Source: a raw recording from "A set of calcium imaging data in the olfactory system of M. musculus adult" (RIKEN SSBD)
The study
In vivo two-photon GCaMP imaging of the adult mouse olfactory system (sensory neurons, their axon terminals in glomeruli, mitral/tufted cells), comparing activity during nasal airflow (natural breathing, artificial sniffing or continuous flow) and during odors at several dilutions.

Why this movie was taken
It is one trial of a series giving valeraldehyde/amyl acetate mixtures under periodic or continuous airflow. Here the label reads 'VALaa' 1:100000 (proportions unknown) with continuous airflow replacing sniff pulses; the odor itself may be pulsed. The cells are mitral/tufted, probably dendrites in glomeruli (inferred); GCaMP variant not recorded. Both panels show the same 509 x 24 µm strip, 0.66 µm per displayed pixel. Top: fluorescence in gray, lightly smoothed. Bottom: dF/F against the mean of 41-46 s, blurred by 4 µm: black no change, red +30%, yellow +80%, white +150% or more, blue -25%, cyan -50%. There are 188 frames, 0.106 s apart, each the mean of 3 scans, covering 41.0-60.8 s of a 315 s recording. Stimulus times are not recorded; the first of six presentations is put at about 48 s, inferred from sampled trials of the series. Detector offset was not subtracted, and motion and bleaching were not corrected. Not chosen for its content; it may be uneventful.

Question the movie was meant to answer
Does fluorescence along the strip change around the presumed odor time under continuous airflow, and if so where, when and in which direction?

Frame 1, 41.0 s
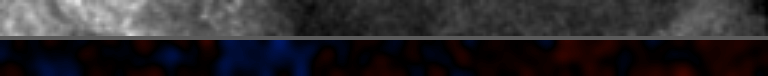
Mitral and tufted cells, the output neurons of the olfactory bulb, are at rest here, with only weak, patchy calcium differences before the presumed odor. Each typically sends one apical dendrite into a glomerulus, where axons of sensory neurons expressing the same receptor release glutamate onto it. Periglomerular and short-axon cells shape that drive and can inhibit neighbouring glomeruli. GCaMP reports calcium entering as the dendrites depolarize and spike, so it lags and smooths the electrical activity. Sensory neurons also respond to airflow itself, partly by mechanosensation, and sniffing normally packages input into bursts. Continuous flow removes that rhythm, so the trial asks whether a dilute valeraldehyde/amyl acetate mixture can still drive, or suppress, particular glomeruli.

The strip crosses a brightly labelled, textured neuropil at one end, a long dim stretch, and a moderately bright patch near the other end. These are probably dendritic tufts of several glomeruli, although brightness mixes expression, focus and resting calcium. A stretch of about 60 µm, where the bright neuropil gives way to the dim region, sits slightly below its baseline mean, while the far end sits slightly above. Such small deviations could be spontaneous activity, tissue motion or photon noise; none yet amounts to a response.

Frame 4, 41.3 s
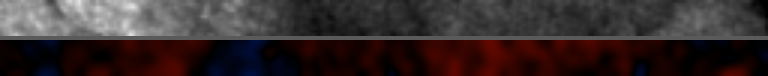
The mitral and tufted cells stay near rest, several seconds before the presumed odor, with no clear glomerular response. In the last tenth of a second, GCaMP fluorescence rises faintly, by about 6% across roughly 115 µm in the middle of the dim stretch, and by a similar amount in part of the bright neuropil. A brief spontaneous burst, or drive from airflow-sensitive sensory neurons, could raise dendritic calcium in several glomeruli together. A small focus shift could look the same, and a single frame cannot separate them.

The zone where bright neuropil gives way to dim stays below its baseline mean throughout, though the dip narrows. That persistence makes photon noise alone a poor explanation. Sideways displacement is also a poor one, because the bright texture moves by no more than about 0.5 µm, too little to produce the dip. A slightly lower calcium level in those dendrites is therefore plausible, though a focus change is not excluded. The slight elevation at the far end has become patchy, so it was probably only a fluctuation.

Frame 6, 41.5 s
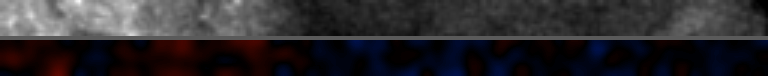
The mitral and tufted dendrites still show no sustained activation. The faint rise across the dim stretch fades within about 0.2 s, leaving that stretch and the far patch slightly below their baseline mean. A change this weak and brief says little about its cause. A short, shared burst could clear this fast if the GCaMP variant is a rapid one, since calcium is pumped out and buffered while the indicator lets go. A small focus change, perhaps from breathing or heartbeat, would also reach several glomeruli at once. Sideways movement is unlikely, because the textured neuropil stays within about 0.5 µm of its place.

The zone between bright neuropil and dim stretch has swung from below baseline to around or slightly above it, so it does not hold a lasting low calcium level. It rises while the dim stretch falls, which a shift common to the whole strip would not readily produce; weak, independent activity in those dendrites is possible. The bright neuropil remains patchily elevated, but too weakly to show that its dendrites are firing more.

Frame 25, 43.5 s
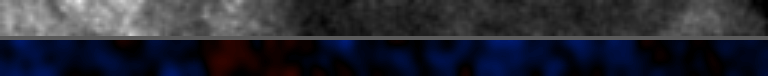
The mitral and tufted dendrites show no sustained activation over these two seconds, but single compartments flicker. The zone between the bright neuropil and the dim stretch gains about 8% in GCaMP signal across roughly 60 µm at 41.6 s and fades by about 42.2 s. The outermost neuropil holds 4-7% from 42.7 to 43.2 s, then drops about 5% below baseline. The middle of the dim stretch rises about 5% at 43.2 s, and by 43.5 s that stretch has fallen slightly below baseline along with most of the strip.

The earlier rises each fill one glomerulus-sized territory and last several frames, so photon noise is a poor explanation, and a focus shift should touch the neighbours too. Weak spontaneous or airflow-driven activity of separate glomeruli fits better. The broad dip at 43.5 s is less clear: inhibition shared through short-axon cells, or a slight focus change, could cause it. Any steady airflow-driven calcium would already be part of the baseline and hidden in dF/F. These swings set a practical floor: an odor response should be larger and stay in one place.

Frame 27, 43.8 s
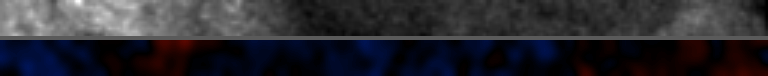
The mitral and tufted dendrites remain near rest, and nothing here stands out as an odor-like activation. The weak GCaMP elevation in the zone between the bright neuropil and the dim stretch fades at 43.6-43.8 s, while its neighbour on the bright side goes from slightly below baseline to slightly above. The signal does not have to travel between them. Each patch stops near the boundary where the two compartments meet, so one glomerulus is probably quieting as the next gains a little calcium, by coincidence or through weak local interaction. Tissue sliding under the scan is unlikely, because the texture stays within about 0.5 µm of its place, far too little to carry a patch across roughly 50 µm. A focus change that affects the two compartments oppositely remains possible.

The dim stretch stays slightly and patchily below baseline, while the far patch rises weakly. Because the regions diverge, inhibition shared across the whole strip becomes less likely, and all these changes stay within the pre-odor fluctuations already seen.

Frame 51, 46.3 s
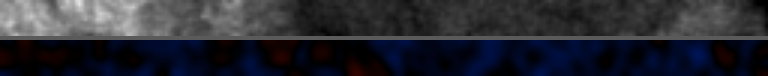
The mitral and tufted dendrites remain near rest through the end of the baseline period, and no glomerulus shows lasting activation or suppression. The clearest change is in the outermost neuropil, where GCaMP dips for about 0.4 s from 45.0 s and reaches about 9% below baseline at 45.2 s. The inner bright neuropil and its dimmer neighbour rise weakly at 45.0 s, then dip slightly by 45.3-45.4 s. The opposite signs meet at the edge of the outer compartment and the texture stays in place, so separate fluctuations of neighbouring glomeruli explain them better than tissue movement. The outer dip could be a lull in airflow-driven input or brief inhibition; nothing here separates these.

Much of the dim stretch is now slightly below baseline, having been patchily above it at 45.4 s. Weak inhibition by local interneurons is possible, but a dip this small needs to persist before it means anything. Because the reference averages 41-46 s, earlier deviations had to roughly cancel at each site. From here, a lasting shift in dendritic calcium can show as a departure from that reference.

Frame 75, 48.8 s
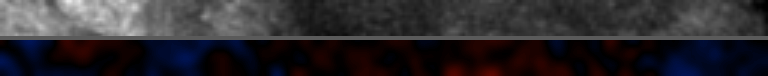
The mitral and tufted dendrites of the dim stretch stay at rest around the presumed odor time, with no gradual build-up of calcium. Averaged over each half of the stretch, GCaMP stays within about 3% of baseline: slightly low at 47.1 s, near zero at 48.0 s, low again at 48.1-48.2 s and barely positive by 48.8 s. If dilute odor has reached the nose by now, it has not yet visibly driven these dendrites.

The far patch is often below baseline from 46.7 s, by about 6% at 47.3-47.5 s and again at 48.1-48.2 s, with recoveries between. Because the dips begin before the presumed odor, odor-evoked inhibition is not their likely cause, although the onset time is itself uncertain.

At 47.1 s the bright neuropil and its dimmer neighbour rise together by about 3-4%. By 47.6-47.8 s the outermost neuropil and the dimmer neighbour are 5-8% below baseline, while the inner neuropil between them changes less. Such separate swings suit glomeruli whose airflow-driven or spontaneous activity varies independently, and none is a sustained response.

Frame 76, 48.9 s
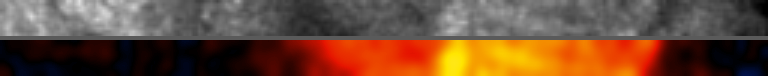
The mitral and tufted dendrites of the dim stretch suddenly fill with calcium, the first clear activation in this trial. Within about 0.1 s, GCaMP rises across roughly 230 µm, by about 40% in the part nearer the bright neuropil and 55-70% in the rest. The bright neuropil and far patch stay near baseline, so a focus shift or whole-field light change is an unlikely cause.

The step in strength within this stretch and its sharp far edge suggest at least two glomeruli with separate inputs, active together. Synchronous glutamate release from sensory axons, probably as odor arrives, could drive bursts in their output neurons; recurrent excitation among dendrites of each glomerulus may sharpen the onset. The timing suits the presumed odor, but a spontaneous shared burst remains possible until the signal persists or repeats. The abrupt start from a flat baseline fits a synchronous volley better than slow recruitment. At this instant the neighbours are silent, so activation is selective, with no visible suppression.

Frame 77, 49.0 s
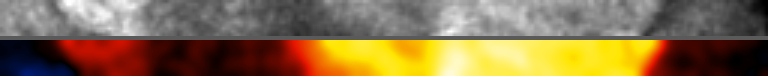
The mitral and tufted dendrites of the dim stretch are still gaining calcium, so the activation is now a growing transient rather than a one-frame jump. In 0.1 s, GCaMP climbs to roughly 75% above baseline in the part nearer the bright neuropil and close to 100% in the rest, peaking near 130% in a narrow band where the two parts meet. The sharp far edge stays put, as a glomerular boundary would. Continued glutamate release and bursting probably add calcium, while GCaMP's slow binding also prolongs the rise.

About 55 µm of the inner bright neuropil now rises by about 15-20%, above its earlier flicker and within sharp edges. This is probably another glomerulus recruited about 0.1 s later by weaker or slower input, so the neighbours are no longer all silent. The outermost neuropil dips slightly, most at its inner side; lateral inhibition could cause that, but dips of this size occurred before the odor. The regions flanking the strong response rise only weakly, possibly from scattered fluorescence.

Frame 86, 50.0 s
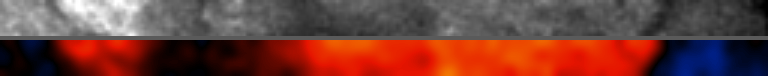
The mitral and tufted dendrites of the dim stretch now fire in repeated bursts rather than one long response. GCaMP there peaks at about 75-100% above baseline near 49.1 s, falls to 35-45% by 49.5 s, jumps back to 65-90% at 49.7 s, then returns to 35-40% by 50.0 s. The two peaks are about 0.6 s apart within fixed edges, which points to pulsed input. That matches the 0.6 s artificial sniff of this series' periodic-airflow trials, so odor may be arriving in sniff-like pulses even though airflow is continuous. Residual breathing is less likely, because the responding glomeruli showed no clear rhythm of that kind beforehand.

The inner bright neuropil pulses too, averaging about 50% at 49.2 s and 35-40% at 49.8 s, each time roughly 0.1 s later. That confirms it responds; weaker or slower receptor drive, or early inhibition, could delay its output neurons.

The far patch stays within about 4% of baseline until 49.9 s, then drops to about 8% below at 50.0 s. Lateral inhibition is plausible, though dips of 6% preceded the odor.

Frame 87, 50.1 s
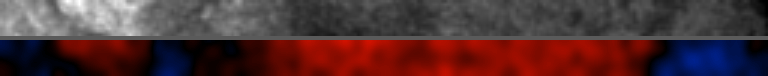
The mitral and tufted dendrites of the dim stretch are between bursts, and their calcium signal is clearing rapidly. In 0.1 s, GCaMP falls from about 35-45% to 15-17% above baseline along the whole active stretch, so its probable glomeruli lose drive together. Synchronized pauses in sensory input would explain this; calcium extrusion and unbinding from GCaMP then set the fall. The inner bright neuropil also drops, from roughly 20% to 7%, so its later peak did not become a prolonged response at full strength.

The far patch stays about 8-9% below baseline and hardly changes, so a uniform focus shift is unlikely to cause most of the fall. Its dip persists as its neighbours' signal fades, which neither proves nor excludes slow lateral inhibition. A new, narrow dip of up to 8% appears in the dimmer compartment just beyond the inner bright neuropil. It could also be inhibition, but that compartment dipped as far before the odor.

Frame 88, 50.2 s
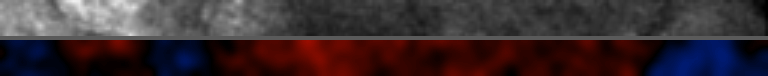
The mitral and tufted dendrites of the dim stretch have nearly finished clearing calcium from the second burst. In another 0.1 s, GCaMP falls from about 15% to about 5% above baseline in the farther part and 9% in the part nearer the bright neuropil. With no new burst, extrusion and buffering are probably winning over calcium entry. The slightly larger remainder nearer the bright neuropil could mean longer firing or slower clearance in those dendrites. The quick return argues against sustained drive from continuous airflow or odor at this moment; if input is pulsed at the earlier interval, another burst should arrive near 50.3 s.

The inner bright neuropil keeps only a patchy elevation averaging about 4%. The far patch stays about 8% below baseline even as its neighbours quieten, so its dip does not follow each burst. Slow inhibition, or a lull in its own input, fits that better than burst-by-burst inhibition. The narrow dip beside the inner neuropil also persists, but at flicker size.

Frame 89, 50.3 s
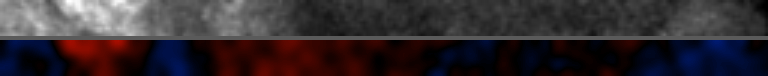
The mitral and tufted dendrites in the farther part of the dim stretch have now cleared their burst calcium, as GCaMP falls from about 5% above baseline to around it. Those nearer the bright neuropil still hold about 4%, and the zone between the two, which never burst, holds about 6%. The farther dendrites had the higher first peak yet return first, so the remainder is not simply left over from a bigger burst. Slower clearance or weak continued firing could maintain it. No third burst has begun, although one would be due about now.

The inner bright neuropil rises again, from roughly 4% to 8%. Its texture moves by well under 1 µm and the change stops at the compartment's edges, so displaced tissue is a poor explanation. Weak continuing activity is plausible, but so small a step does not count as a burst. The compartments on either side dip by about 4-6%.

The far patch recovers slightly to about 5% below baseline, compatible with waning inhibition or returning input.

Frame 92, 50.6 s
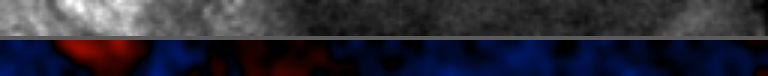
The mitral and tufted dendrites of the dim stretch fall quiet after two bursts, and no third burst comes near the expected 50.3 s. In the farther part, GCaMP slips to about 2% below baseline at 50.4 s and 5% below by 50.6 s. Sensory drive has probably lapsed because an odor pulse train has ended, so two peaks cannot by themselves establish a rhythm. The undershoot has begun to last longer than the single-frame dips of this size before the odor; post-burst inhibition or loss of ongoing drive could cause it.

The zone between the bright neuropil and the dim stretch rises to about 9% at 50.4 s, then returns close to baseline by 50.6 s. It is a separate compartment with similar flickers earlier, so this is probably weak local activity.

The inner bright neuropil holds 6-8% on average, and up to about 15-20% locally, without pulsing. Its texture stays in place, so lingering calcium or weak continuing firing explains this better than displaced tissue. The outermost neuropil, its dimmer neighbour and the far patch sit about 4-7% below baseline, so the dip is shared rather than special to the far patch.

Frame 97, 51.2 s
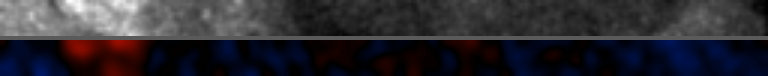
The mitral and tufted dendrites of the dim stretch stay quiet, and their calcium drifts back to rest without a third burst. GCaMP in the farther part remains about 3-5% below baseline until 51.1 s, then reaches roughly baseline by 51.2 s, with weak positive patches nearer the bright neuropil. This undershoot of about 0.7 s averages almost twice as deep as any equally long pre-odor dip there, so a small post-burst drop in calcium is likely, through inhibition or reduced receptor drive. The positive patches are too small to mark a new burst.

The inner bright neuropil holds about 7% throughout, reaching 11% on average and about 20% at its strongest points at 51.1 s, with no pulse like its earlier ones. The elevation keeps the edges of its burst response and persists when the flanking dips largely fade, so prolonged calcium from weak, continuing activity or slow clearance is likely. The outermost dip partly returns at 51.2 s. The far patch stays a few percent below baseline.

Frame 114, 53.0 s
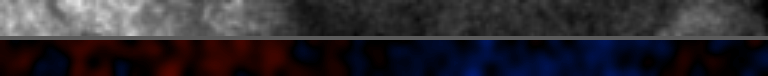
The mitral and tufted dendrites stay near rest, and the inner bright neuropil now loses its lingering calcium signal. GCaMP there falls from about 7-9% above baseline at 51.2-51.3 s to 4% by 52.0 s and near zero at 52.3 s. The dim stretch cleared much faster after its bursts, so if both hold the same indicator, its kinetics alone do not explain this slow tail. Weak continuing drive that wanes, or slower calcium clearance in these tufts, would fit. The dimmer neighbour dips again by about 6% at 52.1-52.2 s, while the inner neuropil fades smoothly, so the two vary independently.

The dim stretch has no third burst. Its farther part turns 3% negative at 52.2-52.3 s, weakly positive at 52.7-52.8 s, then about 4% below baseline at 53.0 s. At 52.9 s the bright compartments and the transition zone rise together by about 5%. Such small reversals match the pre-odor flicker and do not establish inhibition or a new response. The two bursts therefore look like a brief response, with continuous airflow evoking no further visible bursts here.

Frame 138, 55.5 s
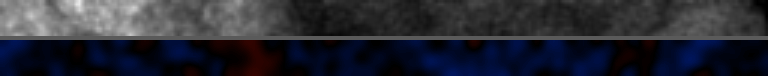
The mitral and tufted dendrites of the dim stretch and the inner bright neuropil stay near rest, while other compartments flicker one at a time. The zone between the bright neuropil and the dim stretch reaches about 10-11% at 53.4 s, extending into its brighter neighbour over about 75 µm in all, and mostly stays a few percent above baseline until about 55 s. The far patch rises alone by about 10% at 54.1 s for roughly one frame. The dimmer neighbour of the inner neuropil then rises by 10% at 54.3 s, having dipped about 5% at 53.8 s.

None of these compartments burst with the presumed odor, and the odor responders do not join in, so this is not a repeat of that response. Each change keeps within one or two glomerulus-sized territories, which suits weak spontaneous or airflow-driven firing better than tissue movement.

By 55.5 s much of the strip sits about 2-5% below baseline, across regions that responded and regions that did not. Focus drift or bleaching explains that more simply than inhibition, although weaker airflow drive is possible. A small positive remnant persists in the transition zone.

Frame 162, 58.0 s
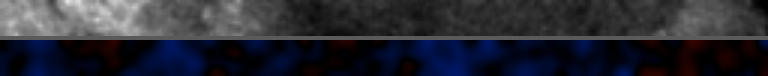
The mitral and tufted dendrites in the farther part of the dim stretch settle slightly below their baseline calcium about 7 to 9 s after the bursts. From 56.0 s GCaMP there averages about 4% below baseline across roughly 110 µm, with the near edge at the same step that divided the stretch during its bursts, and dips to about 6% at 57.5-57.6 s. The nearer part stays about 1% below on average. A focus change would not readily respect that step, so lower ongoing drive or weak inhibition of those glomeruli is possible, and slight bleaching could add to it. It is too small to link to the odor.

Elsewhere single compartments flicker. The transition zone rises 8-9% at 55.6-55.7 s while the outermost neuropil falls 8%, and the dimmer neighbour of the inner neuropil rises about 5% at 56.8 s. The inner bright neuropil, which responded earlier, sits at or below baseline, and joins the outermost neuropil in a broad dip at 57.6 s. The far patch recovers to about baseline at 58.0 s. Weak spontaneous or airflow-driven activity explains these better than renewed odor drive.

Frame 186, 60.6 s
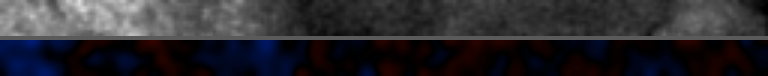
The mitral and tufted dendrites end this stretch near rest, with no further burst about 11 s after the odor-period response. The one rise that tends to return to its place is in the zone between the bright neuropil and the dim stretch, where GCaMP reaches about 5% above baseline across roughly 40 µm at 59.7 s. It averages about 7% over 30 µm at 60.2 s, then turns slightly negative by 60.6 s. Weak spontaneous or airflow-driven firing could do this. These tufts did not burst with the presumed odor, and the inner bright neuropil, which did, stays near baseline, so this is not a delayed repeat of the response.

The far patch reverses sign repeatedly, so it shows no lasting inhibition. The farther dim stretch climbs back toward baseline, weakly positive near 59.2-59.3 s and at 60.6 s, so its earlier low level does not look like steady bleaching.

Under continuous airflow, then, the clear changes were two brief activations of the dim stretch from 48.9 s, echoed about 0.1 s later and more weakly by the inner neuropil. An odor cause is likely but needs the repeat presentations.

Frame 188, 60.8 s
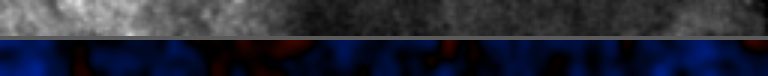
The mitral and tufted dendrites remain near rest as the excerpt ends, with no new burst and no glomerulus singled out. Over 0.2 s, GCaMP goes from patchy deviations of both signs to about 3% below baseline along most of the dim stretch and inner neuropil. The outermost neuropil and the far patch fall furthest, to about 7-8% below, while only small positive patches survive, mainly in the zone where the bright neuropil meets the dim stretch.

Because the dip takes in regions that responded to the presumed odor and regions that did not, a slight focus shift could explain it, and it resembles the widespread dips at 55.5 and 57.2-57.6 s, which reversed. A shared lapse in airflow drive, or inhibition by short-axon cells linking glomeruli, could also lower resting calcium. However, the far patch and outermost neuropil have swung like this since before the odor, and the excerpt stops before persistence can be tested. The two bursts from 48.9 s therefore remain the only clear response, with no established suppression of neighbouring glomeruli.

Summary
Mitral and tufted cells receive glutamate from odor- and airflow-sensitive sensory axons in glomeruli, while local interneurons restrain and synchronize them. GCaMP reports the dendritic calcium that follows, probably in the tufts here. From 41.0 to 48.8 s these dendrites stayed near rest. Fluctuations of 5-9% mostly filled one territory at a time, with fixed edges and little correlation between most neighbours, while tissue texture moved well under 1 µm. They are therefore probably weak activity of separate glomeruli more than movement or noise.

At 48.9 s the dendrites of the dim stretch activated together over about 230 µm, probably in at least two glomeruli. Calcium signal peaked at 75-100% above baseline near 49.1 s, more in one narrow band, fell to 35-45% by 49.5 s, and rose again to 65-90% at 49.7 s. It had largely cleared by 50.3 s. The inner bright neuropil followed each burst about 0.1 s later, averaging 50% and then 35-40%, and kept a weak elevation until about 52 s. No third burst followed by 60.8 s. Later weak rises at 53.4, 55.6 and 60.2 s lay mainly in the zone between the bright neuropil and the dim stretch, which had not burst.

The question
The movie answers this largely. Fluorescence clearly rises soon after the presumed 48 s odor time, from 48.9 to 50.2 s, across the dim stretch, and slightly later and more weakly in the inner bright neuropil. Three companion trials, one with continuous and two with periodic airflow, show the same two bursts in the same places within about 0.3 s of this time, so an odor cause is likely, although stimulus times and a no-odor trial are missing. A small decrease follows in the farther dim stretch, about 4-5% below baseline from 50.5 to 51.1 s. It averages almost twice as deep as any equally long dip there before the odor, and about 10% in both periodic trials, but is barely present in the other continuous trial. Suppression of the non-responding glomeruli is not established here, because they dipped about as far before the odor.

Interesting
1. The dim stretch burst twice, about 0.6 s apart, despite continuous airflow. That equals the sniff period of the periodic trials, yet no clear rhythm of this kind appeared beforehand in the responding glomeruli, so the odor itself was probably pulsed. The two bursts are certain, their cause is not. Recording odor concentration and respiration at the nose, across all six presentations, would settle it.

2. Continuous airflow removes a strong ongoing rhythm. In the periodic trials the outermost neuropil, the dimmer neighbour and the far patch swing with each sniff before odor, as mitral and tufted cells are known to do [PMC7378796], and during odor the outermost neuropil and the transition zone average 10-17% below baseline. No drop of that size appears here. Other mitral/tufted glomeruli also show odor suppression alongside excitation [PMC11908152]; perhaps it is visible mainly against airflow drive. Repeated interleaved trials, with sensory axons imaged too, would test whether input falls or inhibition rises.

3. The inner neuropil stayed about 8% elevated, up to 20% locally, around 51 s, after the stronger responder had cleared. A similar tail in the other continuous trial, and stable texture, make it likely to be real. Continuing weak drive or slower calcium clearance could sustain it. Adding electrophysiology would show whether firing continues.

